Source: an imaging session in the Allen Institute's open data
# Cholinergic input to motor cortex swings wider as a mouse stops succeeding

A mouse is losing at a task. Rewards thin out, it mostly stops licking, and its motor cortex grows quiet. One might expect the cortex's supply of acetylcholine, a transmitter linked to attention and learning, simply to fade too. In this session the axons that carry it did something else. Their activity went from a fairly steady level to large, slow waves with deep lulls between them, and their response to the start of each trial grew at least fourfold. They signalled that something had begun, or that the mouse was moving, and they barely marked the water it was working for.

One cell that did mark the water was the very neuron the mouse was supposed to use to earn it. That neuron fired hardest just after the reward, too late to help.

## The circuit and the experiment

Most cortical acetylcholine comes from the basal forebrain, whose neurons send thin, branching axons across the cortex. From other work, these axons share a signal that follows arousal and movement over millimetres (Collins and colleagues, eLife, 2023). The parent cells also respond to cues, punishments and rewards, especially surprising rewards (Hegedüs and colleagues, iScience, 2022). They could therefore set the state of a cortical circuit, tell it when an action has paid off, or both.

Here the two sides were watched together in a 16-week-old male mouse. Cortical neurons carried a red calcium indicator, jRGECO1a. Cholinergic axons carried a green one, jGCaMP8s, delivered by a virus injected at coordinates that correspond to the rear of the basal forebrain. A two-photon microscope imaged a patch of primary motor cortex 0.56 mm wide, 19 times a second for 23 minutes. The patch held 265 identified neurons, probably in layer 2/3, though the depth was not recorded.

The task was a brain-computer interface. Each trial began with a water spout being pulled away, followed 0.18 s later by a tone. Whenever one chosen cell, the conditioned neuron, was brighter than a fixed threshold, the spout moved closer. If it arrived within 10 s, the next lick released water. The mouse earned 69 rewards in 120 completed trials, including all of the first 15 but only 3 of the last 23.

Percent changes below are changes in fluorescence. The axon signal pools about 50 stretches of fibre, and it reports their calcium, which is only a proxy for release. Neuropil, the mesh of processes between cell bodies, serves as a summary of local cortical activity. No pupil or body video was available, so licks and tiny displacements of the brain stand in for movement.

## Cortex rarely bursts without the axons

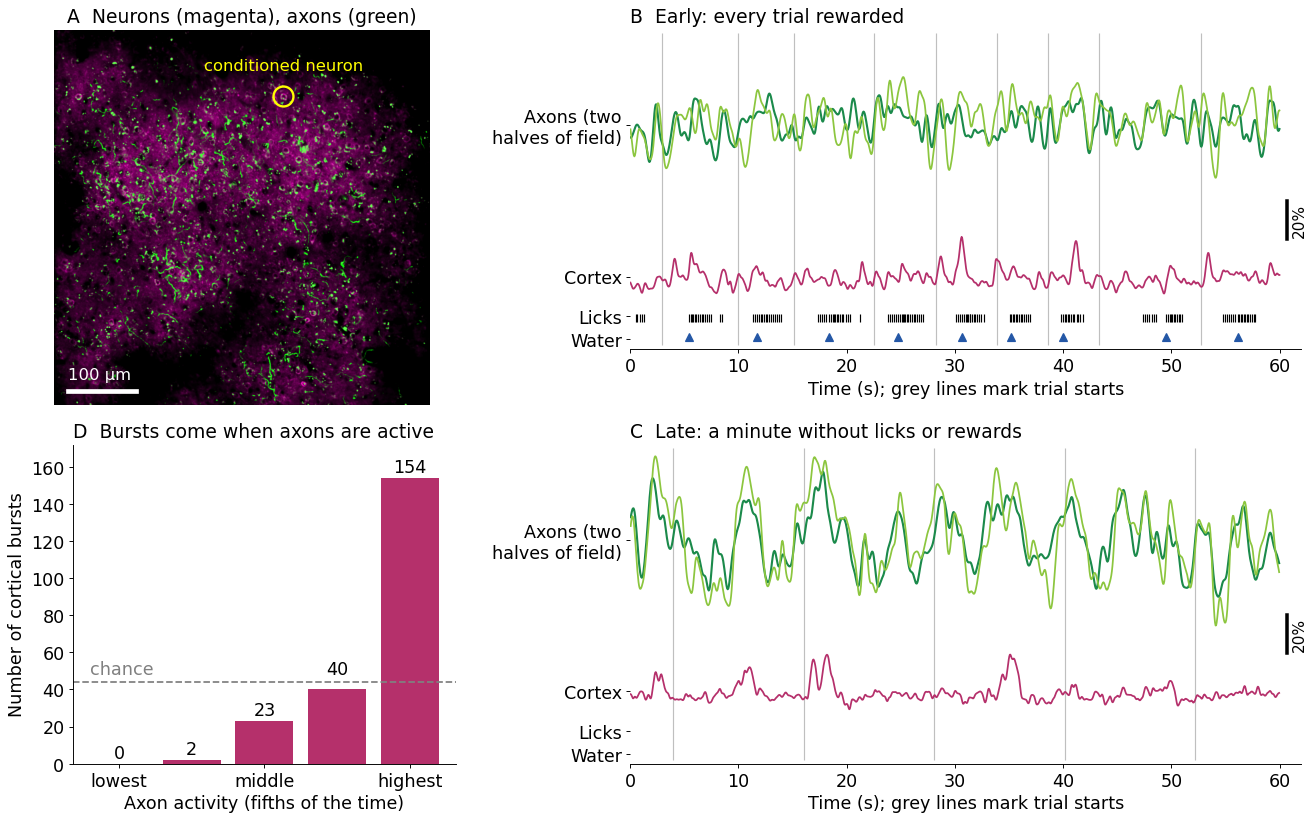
The axons rose and fell together. Fibres in the left and right halves of the field had a correlation of 0.70 (panels B and C). The cortex had a different rhythm, with quiet stretches broken by 219 field-wide bursts. A typical burst lasted 0.7 s and brightened the neuropil by 17%. About 108 neurons, 41% of the total, took part beyond what the surrounding glow could explain, though a typical single burst drew a clear calcium event from only about 17.

These bursts almost always came with a rise in the axons. Of the 219, 211 peaked while the axons were above their median level, where chance would give about half. The most active fifth of the axons' time held 154 bursts and the least active fifth held none (panel D). The two rose as one event: a second before a burst peaked, the axons were as often below their median as above it. Nor did every cholinergic rise bring a burst. Only 46% of the axons' 322 peaks came with one.

The bursts were probably movements. The brain's frame-to-frame displacement doubled during them, and it marked them at least as reliably as the axons did. About half came with licking, and bursts without licks recruited nearly the same neurons (the two patterns correlated at 0.92). Yet the axon signal was not simply an optical side effect. Only about 1% of the red signal leaked into the green. Bright specks in the same tissue, presumably inert pigment (many of the green dots in panel A), shared the motion but did not brighten with the axons.

It is tempting to say that acetylcholine permits the bursts. A simpler explanation is a common drive, with small stirrings enough to recruit the basal forebrain and only larger movements recruiting this patch of cortex. That would fit work in visual cortex, where cholinergic axons signal whether a mouse is running more than how fast, and where stimulating them alone does not drive local neurons (Yogesh and Keller, eLife, 2024).

## The axons answer the spout before the tone sounds

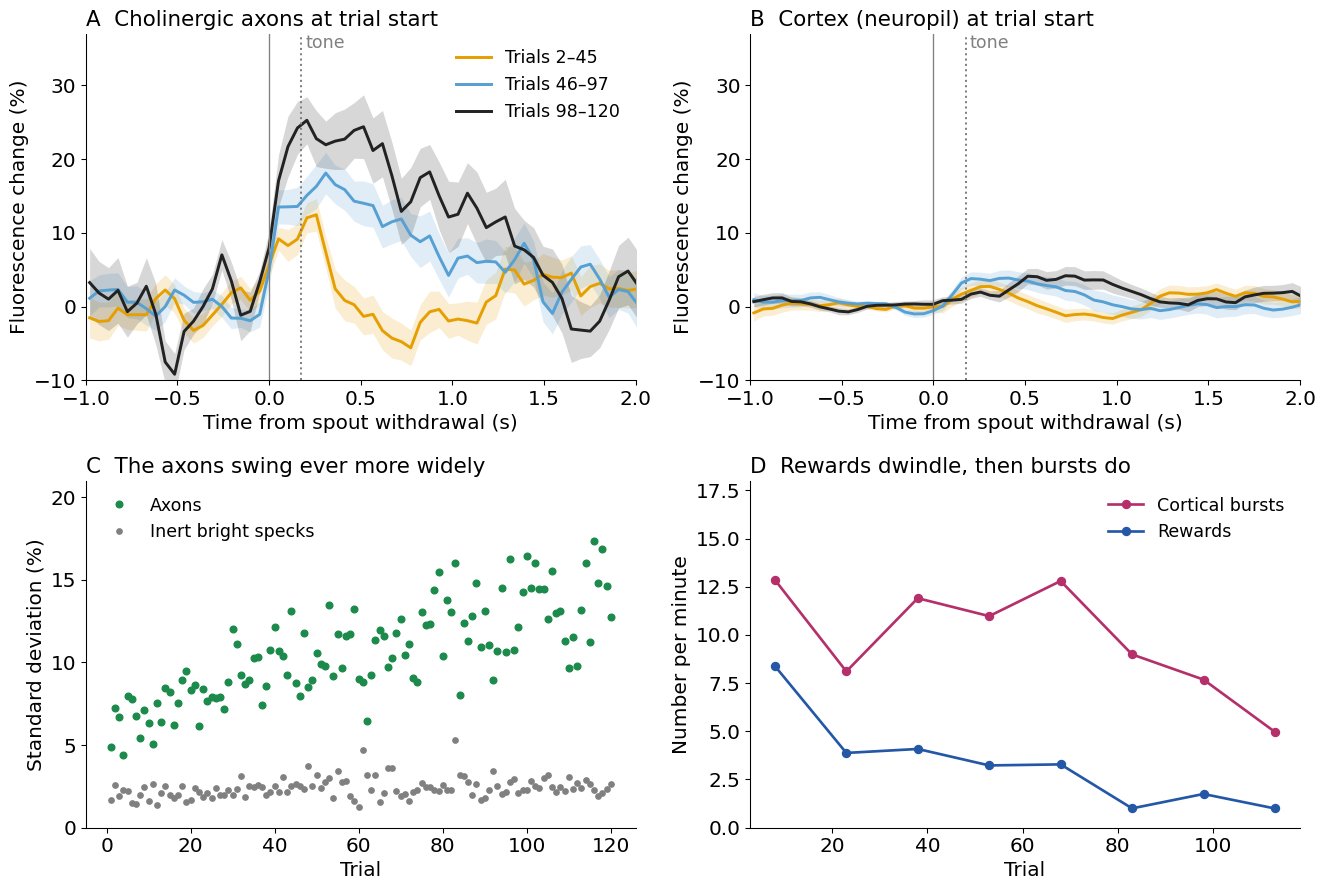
The axons jumped by 14% within a tenth of a second of the spout's withdrawal, before the tone (panel A; shading shows standard errors). The jump appeared in both halves of the field and not in the inert specks. Cortex responded later and weakly. Over the first half second the neuropil rose by about 2% (panel B), and only 25 of the 265 neurons were reliably excited.

The size of the axon response depended on what the mouse was already doing. In the 37 trials that began while the brain was moving, the axons were already raised; they jumped by only 6% and gained just 2% over the first half second. From stillness the jump was about three times as large, and it needed no obvious movement. In the 32 trials in which the brain stayed nearly still, the axons jumped by 15% and averaged 13% over the half second. In the 50 in which the mouse then stirred, they jumped by 19% and averaged 22%.

The probable sequence is a fast sensory alert, set off by the sound or feel of the moving spout, which has most room to show in a resting mouse and is reinforced if the mouse stirs. Cholinergic neurons at the rear of the basal forebrain are known to be especially responsive to sounds and to movements of the face (Robert and colleagues, eLife, 2021). The alert gave no sign of preparing the mouse to succeed. Once time in the session was allowed for, its size did not predict whether the trial would be rewarded.

## Cholinergic waves grow as performance falls

The response to trial start did not wear off with repetition. It averaged 5.5% up to trial 45, 15% in trials 46 to 97, and 24% in the last 23 trials. Early on it was over in about 0.4 s, and late in the session it lasted more than a second. Part of the growth arose because the mouse was already moving at 45% of the early starts and only 13% of the late ones, but the response tripled even among starts from stillness. The cortical response stayed small throughout, at 1.5%, 3.0% and 2.1%.

The axons' ongoing activity changed in the same direction (panel C). Its standard deviation doubled, from 7.5% in the first 15 trials to 15% in the last 23. The swings took the form of waves lasting seconds, and the correlation between the two halves of the field climbed from 0.46 to 0.79. Meanwhile cortical bursts fell from about 11 a minute through most of the session to 4.5 at the end (panel D). The axons still peaked about 16 times a minute, but at most a quarter of those late peaks came with a burst, compared with about half earlier.

The waves grew mainly because their troughs deepened. Between the first 15 trials and the last 23, the crests dimmed by 10%, close to the 14% lost by the inert specks, while the troughs fell by 32%. The average fell by about 20%, so overall cholinergic activity may have declined a little. A shakier or noisier image does not explain the waves. Brain motion declined, the specks' fluctuations stayed between 2% and 3%, and random noise would have made the two halves less alike.

My guess is that the mouse drifted from sustained engagement into quiet wakefulness broken by brief arousals. A busy animal would keep its cholinergic neurons steadily active, leaving a trial start little to add. In an idle animal each trial start would be a small awakening. In favour of this, the waves were smaller on the late trials that did earn water (11.7%, against 13.6% on misses). Against it, elapsed time predicted their size much better than success did, and they began to grow while the mouse was still winning most trials. Satiety, fatigue and slow changes in the indicator or the focus cannot be separated in one session.

## The axons rise before the tongue arrives

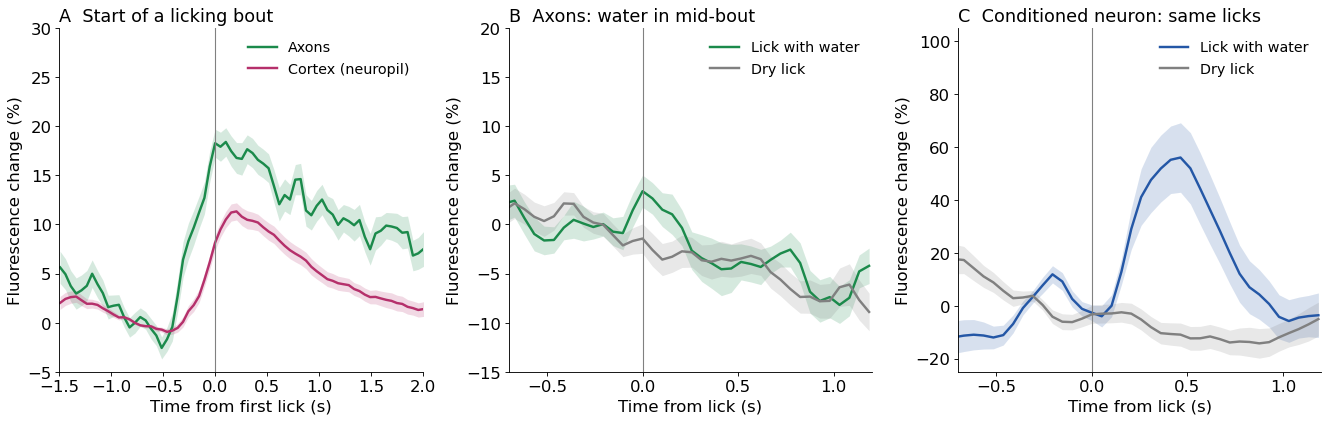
Across 112 bouts of licking, the axons rose by 17% and were halfway to their peak 0.23 s before the first contact with the spout (panel A). The neuropil reached its halfway point 0.07 s before contact and the average neuron 0.04 s before. The axons stayed raised while licking continued. Around cortical bursts they had a similar lead over the neuropil, 0.20 s.

This lead does not show that acetylcholine starts the action. A lick registers only when it reaches the spout, and the brain had already begun to move 0.15 s before contact. At cortical bursts its motion rose within about a tenth of a second of the axons. The green indicator is also faster than the red one, which probably accounts for some of the gap. The dip half a second before licking should not be read as preparation either, because a bout by definition follows a pause. The likeliest account is that the basal forebrain receives word of a movement at about the time the muscles do.

## Water adds little to the cholinergic signal

A teaching signal should tell a lick that brings water from one that does not. The mouse often began licking before the spout had fully arrived, so 28 rewards fell well inside a bout and can be compared with 48 dry licks in mid-bout. From 0.15 to 0.7 s afterwards, the axons had declined by 3.2% after water and by 3.6% after a dry lick, which is no difference (panel B).

Nor did water enlarge the rise at the start of a bout. That rise was 16% in the 16 bouts whose first lick was rewarded and 18% in bouts far from any reward. The axons also did not respond when time ran out on the 51 missed trials, but that says little about failure. No cue marked the moment, and the spout stayed in place until the next trial began 1.8 s later.

For about 0.2 s around the rewarded lick, the axons were slightly higher than around a dry one. This is doubtful evidence of an outcome signal. The gap ranges from under 1 to about 6 percentage points depending on which dry licks serve for comparison, and it coincides with the spout's arrival and with electrical interference as the water valve opens.

The approaching spout made water predictable, and anticipated rewards are known to evoke only weak cholinergic responses (Robert and colleagues, 2021). That is the probable explanation for water adding so little. A small group of reward-sensitive fibres could also be hidden in the pooled signal, and licking may already have pushed the indicator towards its ceiling.

## The conditioned neuron responds to the reward it should be earning

The same licks drew a sharp distinction from the conditioned neuron (panel C). It rose by 41% after water in mid-bout and fell by 10% after a dry lick. It rose after 53 of all 69 rewards, peaking 0.36 s after the valve opened, and its reward response was the second largest among the 265 neurons. It had no response to trial start, though cells are normally chosen for this task partly for that reason.

The task guarantees some activity in this cell just before the spout arrives, so the peak might have been the tail of a successful effort. Seven trials argue against that. In them the mouse waited between 0.5 and 5 s before collecting its water. The neuron changed by only 3% after the spout arrived, and then rose by 129% on average after the rewarded lick. The response did weaken with time, from more than 50% over the first 46 rewards to 10% over the last 23, partly because the cell was by then more active beforehand.

Such selectivity was rare. Eleven neurons preferred the wet lick and five the dry one, where chance would give one or two of each. These cells probably receive input about water in the mouth, or about the switch from reaching with the tongue to drinking. The pooled cholinergic signal is an unlikely source, since it hardly told the two licks apart.

## The neuron shows no learning, and the task slips out of reach

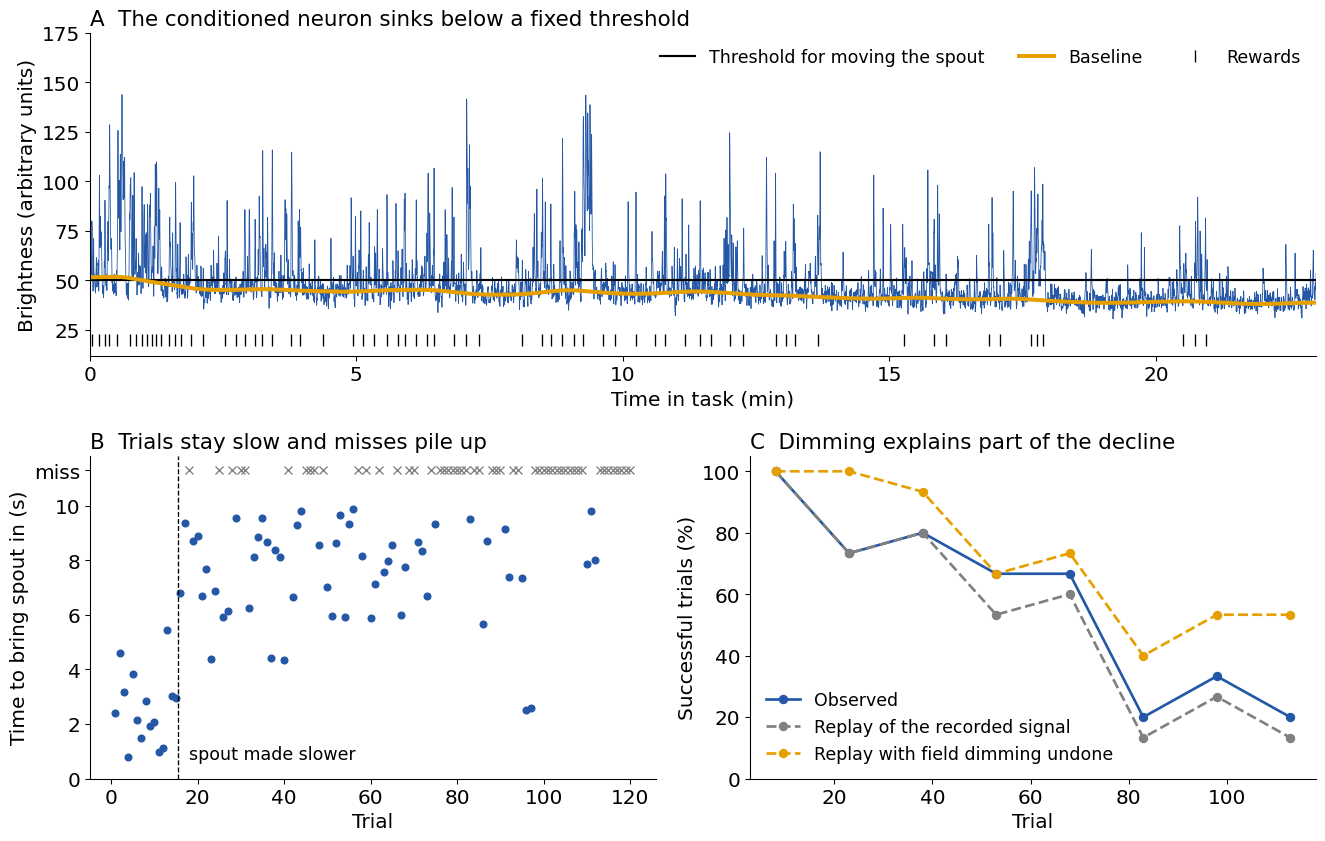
In this task, mice on average about double the conditioned neuron's activity within 40 trials, and most of the spout's travel comes in the last second before reward (Daie and colleagues, bioRxiv preprint, 2026). Neither happened here. After trial 15 the rule was made harder, so that full speed required 2.7 times as much fluorescence above threshold. The median time to success went from 2.4 s to 8.1 s and stayed near there (panel B). The mouse succeeded in 43 of the next 60 trials and 11 of the final 45.

While it controlled the spout, the neuron averaged 18% above its baseline in the easy trials, 12% to 13% from trial 16 to trial 97, and 9% thereafter. It was more active just before the last few successes, but by then only strong activity could succeed.

Much of the success needed no skill. As in the published task, the threshold sat at the neuron's median resting brightness, so even noise could cross it. An approximate reconstruction of the spout's rule, which reproduces 108 of the 120 outcomes, suggests that a third to a half of the spout's travel came from flicker while the cell was near baseline. The last second of a hard trial supplied only about 14%. Activity recorded from the same neuron at rest before the task would have won roughly 80% to 90% of the hard trials.

That arrangement was fragile. The field dimmed by 10% on average over the session, and the conditioned neuron's baseline fell by 22% while the threshold stayed put (panel A). The dimming was uneven, 3% in one quarter of the field and 15% around this cell, and some specks brightened while others faded by half. That points to a slow drift of focus on top of any bleaching. Undoing the field's average dimming raises the reconstructed successes in the last 45 trials from 8 to 22 (panel C), and undoing the local dimming raises them to about 30. The neuron's large calcium events also fell from 20 a minute to fewer than 5, though about a third of the early ones closely followed rewards.

So the mouse may have given up partly because the apparatus stopped paying. My guess is that learning had little to work with from the outset. Rewards often followed flicker that the mouse could not control, and the neuron's most dependable firing came after the outcome was settled.

## Half the neurons show no clear response to the task's events

The start of licking was the event that engaged this patch most. It excited 111 neurons, 22 of them before the tongue made contact. Reward, together with the licking around it, excited 41. The uncued end of a failed trial changed four, about the number expected by chance. The licking count is soft: it falls to 80 under stricter removal of neuropil, and to about 50 or fewer if activity that covaries with brain motion is discarded. That last figure probably throws away real movement-related firing as well as artefact.

In all, 132 neurons, half the population, had no detectable response to these events or to trial start. They were as bright as the others but fired sparsely, with a median of about 6 clear calcium events in the session against 20 for responsive cells, so weak responses would have been missed. Even so, 54 of them brightened with the field-wide bursts, some perhaps only through the surrounding glow. Many may be tuned to movements of the limbs or body that the task neither asked for nor measured.

## What this session suggests

In this one mouse, cholinergic input to motor cortex behaved mainly as a signal of alerting and movement. It accompanied nearly every large cortical event, but it could also swing widely while the cortex stayed quiet. It did so most late in the session, when the animal was achieving least and the axons sank furthest between peaks. A large cholinergic response to a trial's start was therefore no sign of good performance. Whether a sharper reward signal appears in these axons on days when the mouse does learn is a question that this session cannot answer.

